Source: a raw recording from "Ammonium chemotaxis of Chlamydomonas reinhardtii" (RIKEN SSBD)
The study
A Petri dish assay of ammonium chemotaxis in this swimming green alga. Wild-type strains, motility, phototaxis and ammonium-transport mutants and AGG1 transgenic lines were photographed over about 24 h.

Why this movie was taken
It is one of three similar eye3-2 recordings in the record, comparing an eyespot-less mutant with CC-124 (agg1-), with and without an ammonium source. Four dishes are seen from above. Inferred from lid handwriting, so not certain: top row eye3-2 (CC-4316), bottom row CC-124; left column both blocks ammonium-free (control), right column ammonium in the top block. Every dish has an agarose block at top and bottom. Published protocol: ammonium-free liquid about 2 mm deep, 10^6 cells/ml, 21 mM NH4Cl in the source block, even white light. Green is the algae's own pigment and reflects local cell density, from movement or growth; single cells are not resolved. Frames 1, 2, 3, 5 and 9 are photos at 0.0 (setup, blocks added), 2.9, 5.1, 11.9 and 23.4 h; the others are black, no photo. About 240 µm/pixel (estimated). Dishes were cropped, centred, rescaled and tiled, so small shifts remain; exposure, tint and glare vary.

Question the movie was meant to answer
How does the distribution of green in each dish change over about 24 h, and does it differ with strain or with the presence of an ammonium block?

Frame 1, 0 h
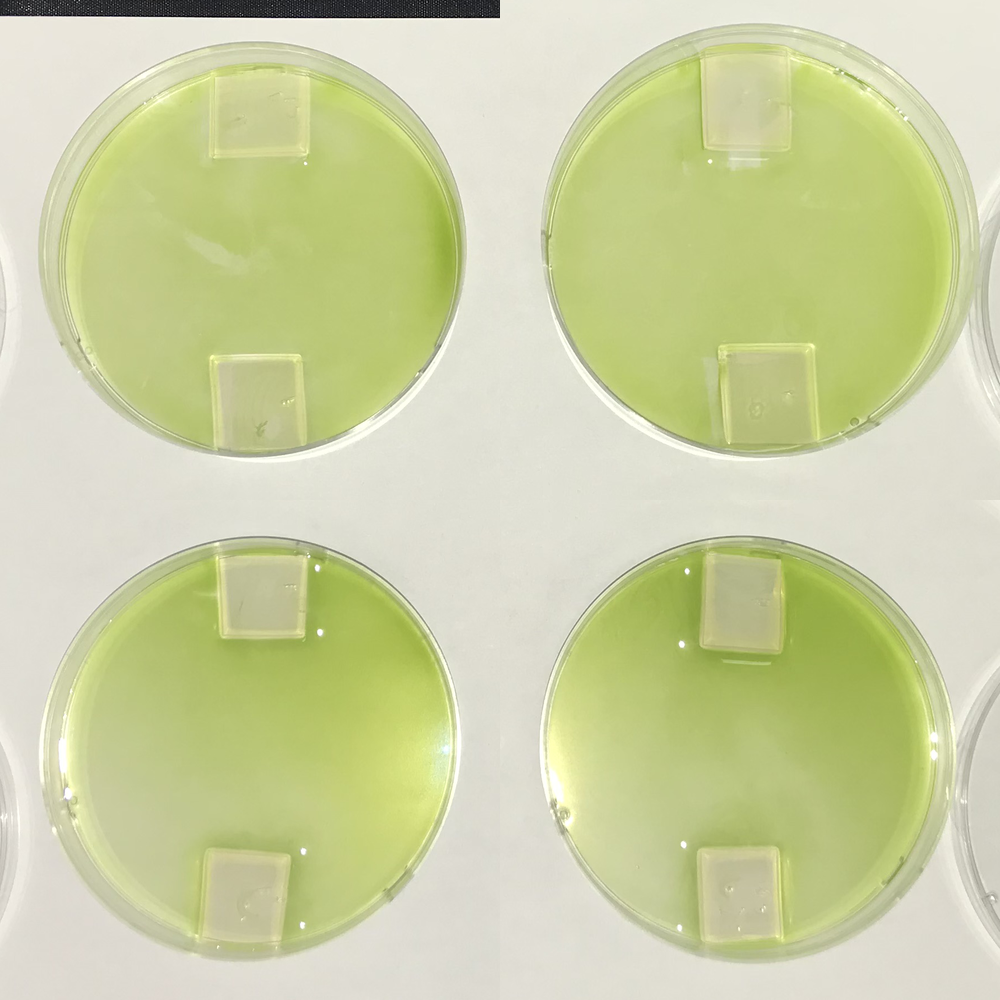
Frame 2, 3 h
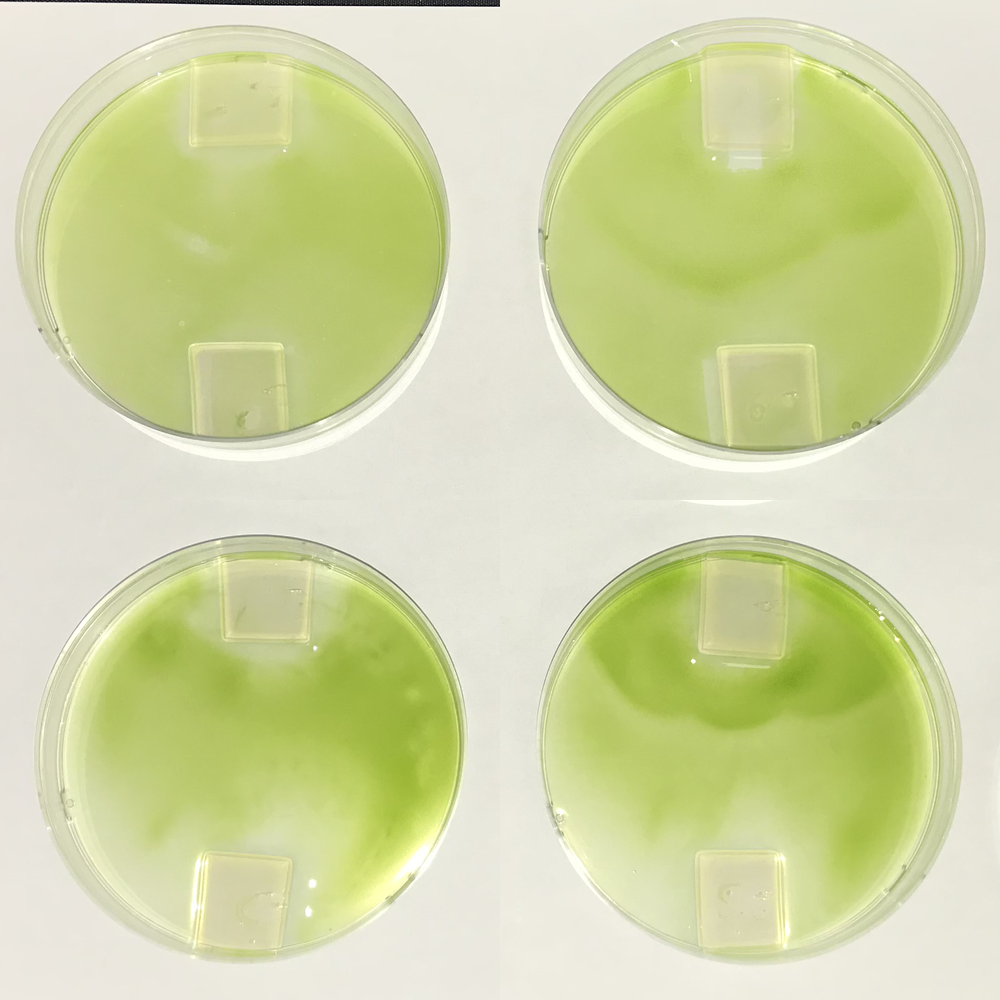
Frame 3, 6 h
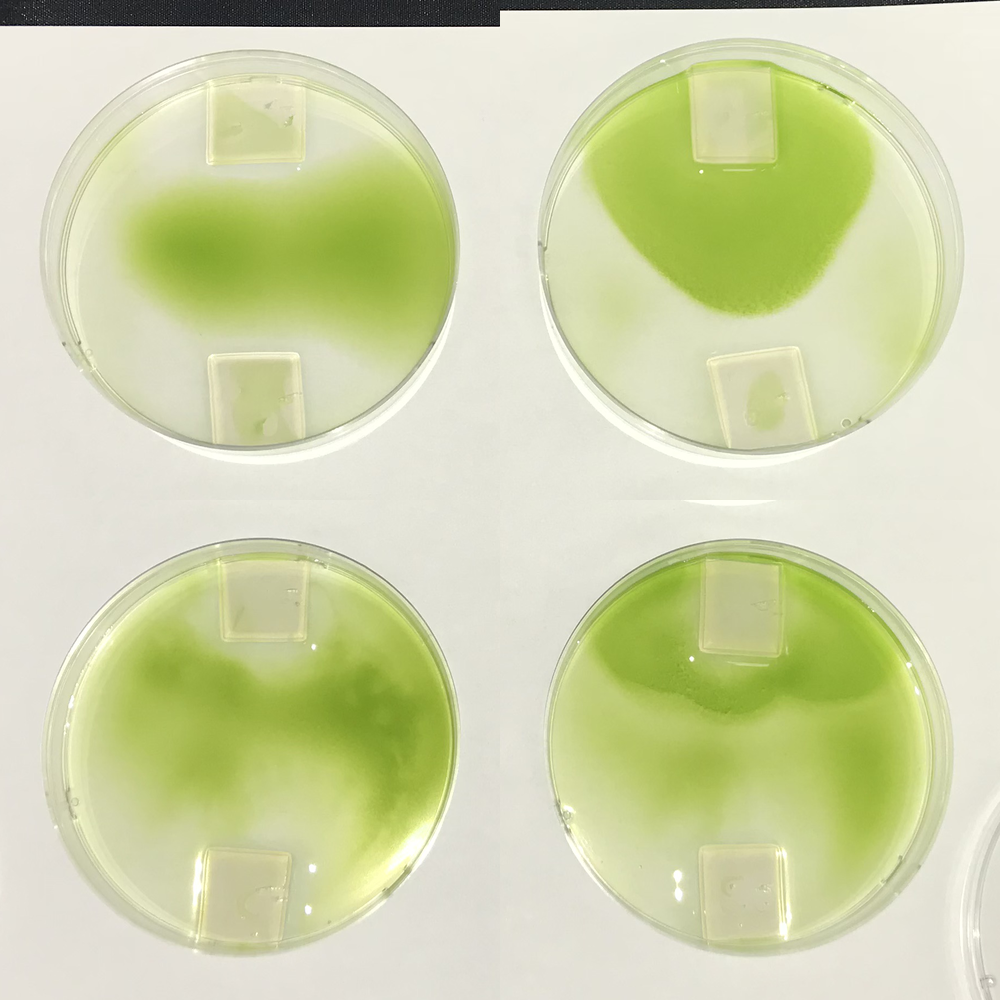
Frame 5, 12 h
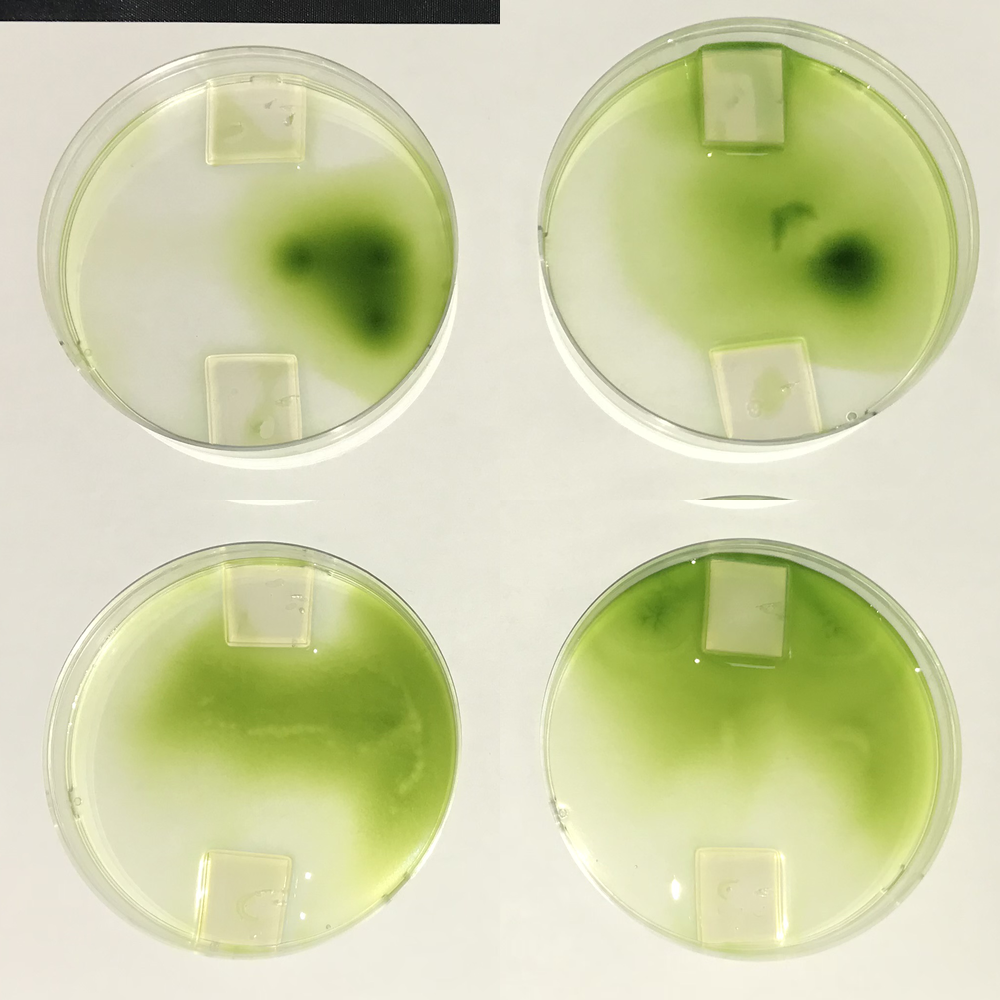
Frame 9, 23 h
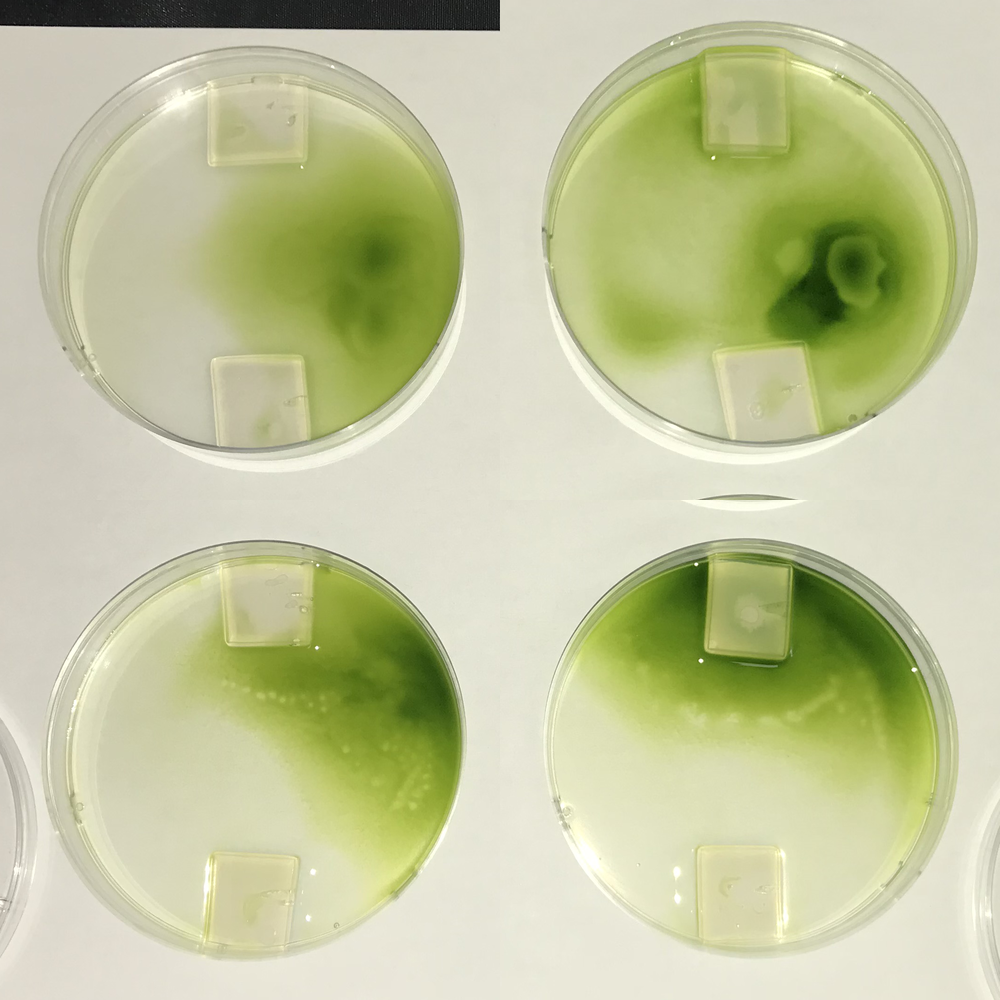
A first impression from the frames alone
Eye3-2 cells first pile up in a thin arc, then pack the enclosed area into a uniform, sharp-edged zone. Seen: at about 3 h the eye3-2 cells form only a narrow arc, with near-starting density both inside and outside it. By about 5 h the enclosed area is uniformly dense up to an abrupt, finely granular edge, and the rest of the dish is almost empty. A smooth attractant gradient would be expected to give a graded crowd with its peak at the source, not a flat plateau with a step. Inference: cells may accumulate first at a boundary and then be held inside it, as if entry were allowed and exit blocked at a threshold ammonium level. Alternatively, a density front from salty liquid leaking from the block could collect cells mechanically. CC-124 already has a filled zone at 3 h, so the strains may reach this state by different routes or at different speeds.

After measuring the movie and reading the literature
Algae fill a sharp-edged zone around ammonium
In photographs of three dishes, swimming algae lacking an eyespot first gathered in an arc about 3 cm from an ammonium block, and in both dishes photographed again at 5 hours they had filled the area behind it up to an abrupt edge; why they do so is untested.

The cause is not settled: the tests that would decide it (single-cell tracks across the edge, an ammonium map, a flow tracer, a paralysed strain, a salt-matched block) cannot be run on these photos, and the simplest trapping model failed when I tried it.

What is seen is repeatable. Eye3-2 algae offered ammonium form an arc or front about 3 cm from the block by 2.0-2.9 h in 3 of 3 dishes. In 2 of 2 dishes photographed at 5 h, the area behind is filled up to a steep edge and the outside is nearly empty. At 5 h a large drop occurs on 11/11 and 8/11 rays, against 3/11 and 0/11 in the eye3-2 controls. CC-124 with ammonium also makes fronts, so this is not peculiar to the eyespot mutant.

Some of the first description is too strong. A mild step already exists at 3 h. The filled zone is a low dome in red light, densest in the middle rather than at the source. A granular edge appears in one dish of two. A different route in CC-124 is clear on one day of three. Control dishes also lose cells from top and bottom, so the clearing is partly independent of ammonium.

Could cells enter freely and be turned back at the edge? A fixed one-way boundary present from the start would have filled the zone well before 3 h. Matching both photos requires it to switch on minutes before the picture, and the fit is still poor. Trapping must strengthen with time, move, or be replaced by another rule, such as climbing only within a narrow concentration range. Still images cannot distinguish these.

Fluid movement may shape the edge. It advanced less than a diffusing threshold should on 22 of 22 rays in two dishes, although a draining block, uptake or the dish wall could slow it too. The source paper's dye spread as if diffusing 32 times faster than published, attributed there to image analysis. Paralysed pf14 cells hardly gather near blocks, which argues against purely mechanical collection but would not reveal a faint arc.

Nearest paper opened: PMC10319813, the same assay. It reports eye3-2 chemotaxis and, for other strains, central gathering followed by group movement. I found no description of this arc, edge or slow advance; its Supplementary Fig. S7 could not be viewed. Each image is one exposure, so time averaging did not create the edge, but it sums through the liquid's depth, and a layer on the floor would look alike.

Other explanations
(1) Exit-only turning at a threshold (first reader's idea): ~20% as the main cause; the constant, fixed version came out against, a strengthening or moving one is untested.
(2) Chemotaxis limited to a narrow concentration band, wandering above it: ~20%. Predicts a plateau and front too; not separable in still photos. (1) and (2) are the two versions of the response in the best explanation.
(3) Self-generated gradient from uptake: ~15%. Slow edge is compatible; the paper's amt4 mutant still responds, which argues against but does not exclude it.
(4) Mechanical sweeping by salty flow alone: ~15%. For: front shape, slow edge. Against: paralysed pf14 had CI <1.22 by 12 h in 3 experiments, but CI samples only around blocks and could miss a faint arc; the far dish also empties.
(5) Ammonium-independent gathering superposed: certain to contribute (control bands), ~5% as sole cause.
(6) Camera or processing: <3% for the edge. Each frame is a single exposure, cropped and rescaled, so no time averaging or projection along the series; but it is a sum through 2 mm depth, so a layer on the floor would look the same. The +/-2-3 degree ray fan slightly broadens edges. Log(R/B) flattens the plateau.
Strain: a filled CC-124 zone before eye3-2's is clear on 1 of 3 days (8/24). Early fronts are nearer the block in CC-124 in 3 of 3 (17, 22, 16 mm against 30, 26, 31), but n is 3 and light differs by dish row.

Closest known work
Nearest: PMC10319813 (opened), same assay and strains; early central gathering read as collective migration. Left as new: the arc, the filled zone with a steep edge and its slow advance, in eye3-2.
PMC11621555 (opened by keyword): ammonium lane assay; wild type switches beat pattern less when swimming up-gradient. A possible steering rule; no edge in passages read.
PMC12478192 (opened by keyword): Euglena confined to lit shapes by turning at the rim, nearly uniform inside. Similar outcome; light, not a chemical.
PMC3073933 (opened by keyword): Paramecium gathers in an attractant strip; no arc-then-fill in passages read.
PMC4794234 (opened by keyword): self-generated gradients give a denser leading wave; amoebae.
PMC4844308 and PMC7960630: listed, not opened.

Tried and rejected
Lowered after checking: a fixed one-way boundary from the start (best mean error 0.45 against 0.22 for onset at 2.85 h); my first toy run looked favourable only because onset was hand-picked. Rejected: strictly uniform plateau; different strain routes as a general claim; the idea that edges are absent in controls (3/11 rays >0.6 in main control at 5 h). Circle fitting of dishes was inconsistent; block faces and scales were read by eye, a few percent uncertain. In a check several rays locked onto the wrong step on 8/27; a check replaces them, though one CC-124 ray (46.8 mm) is also wrong. The steep patch in 8/27 frame 1 is dark spots by the block, not an arc. A time-lapse could not be opened. Searches 17-19, 25, 26, 28, 29, 31, 32 found no description in Chlamydomonas; open papers only.

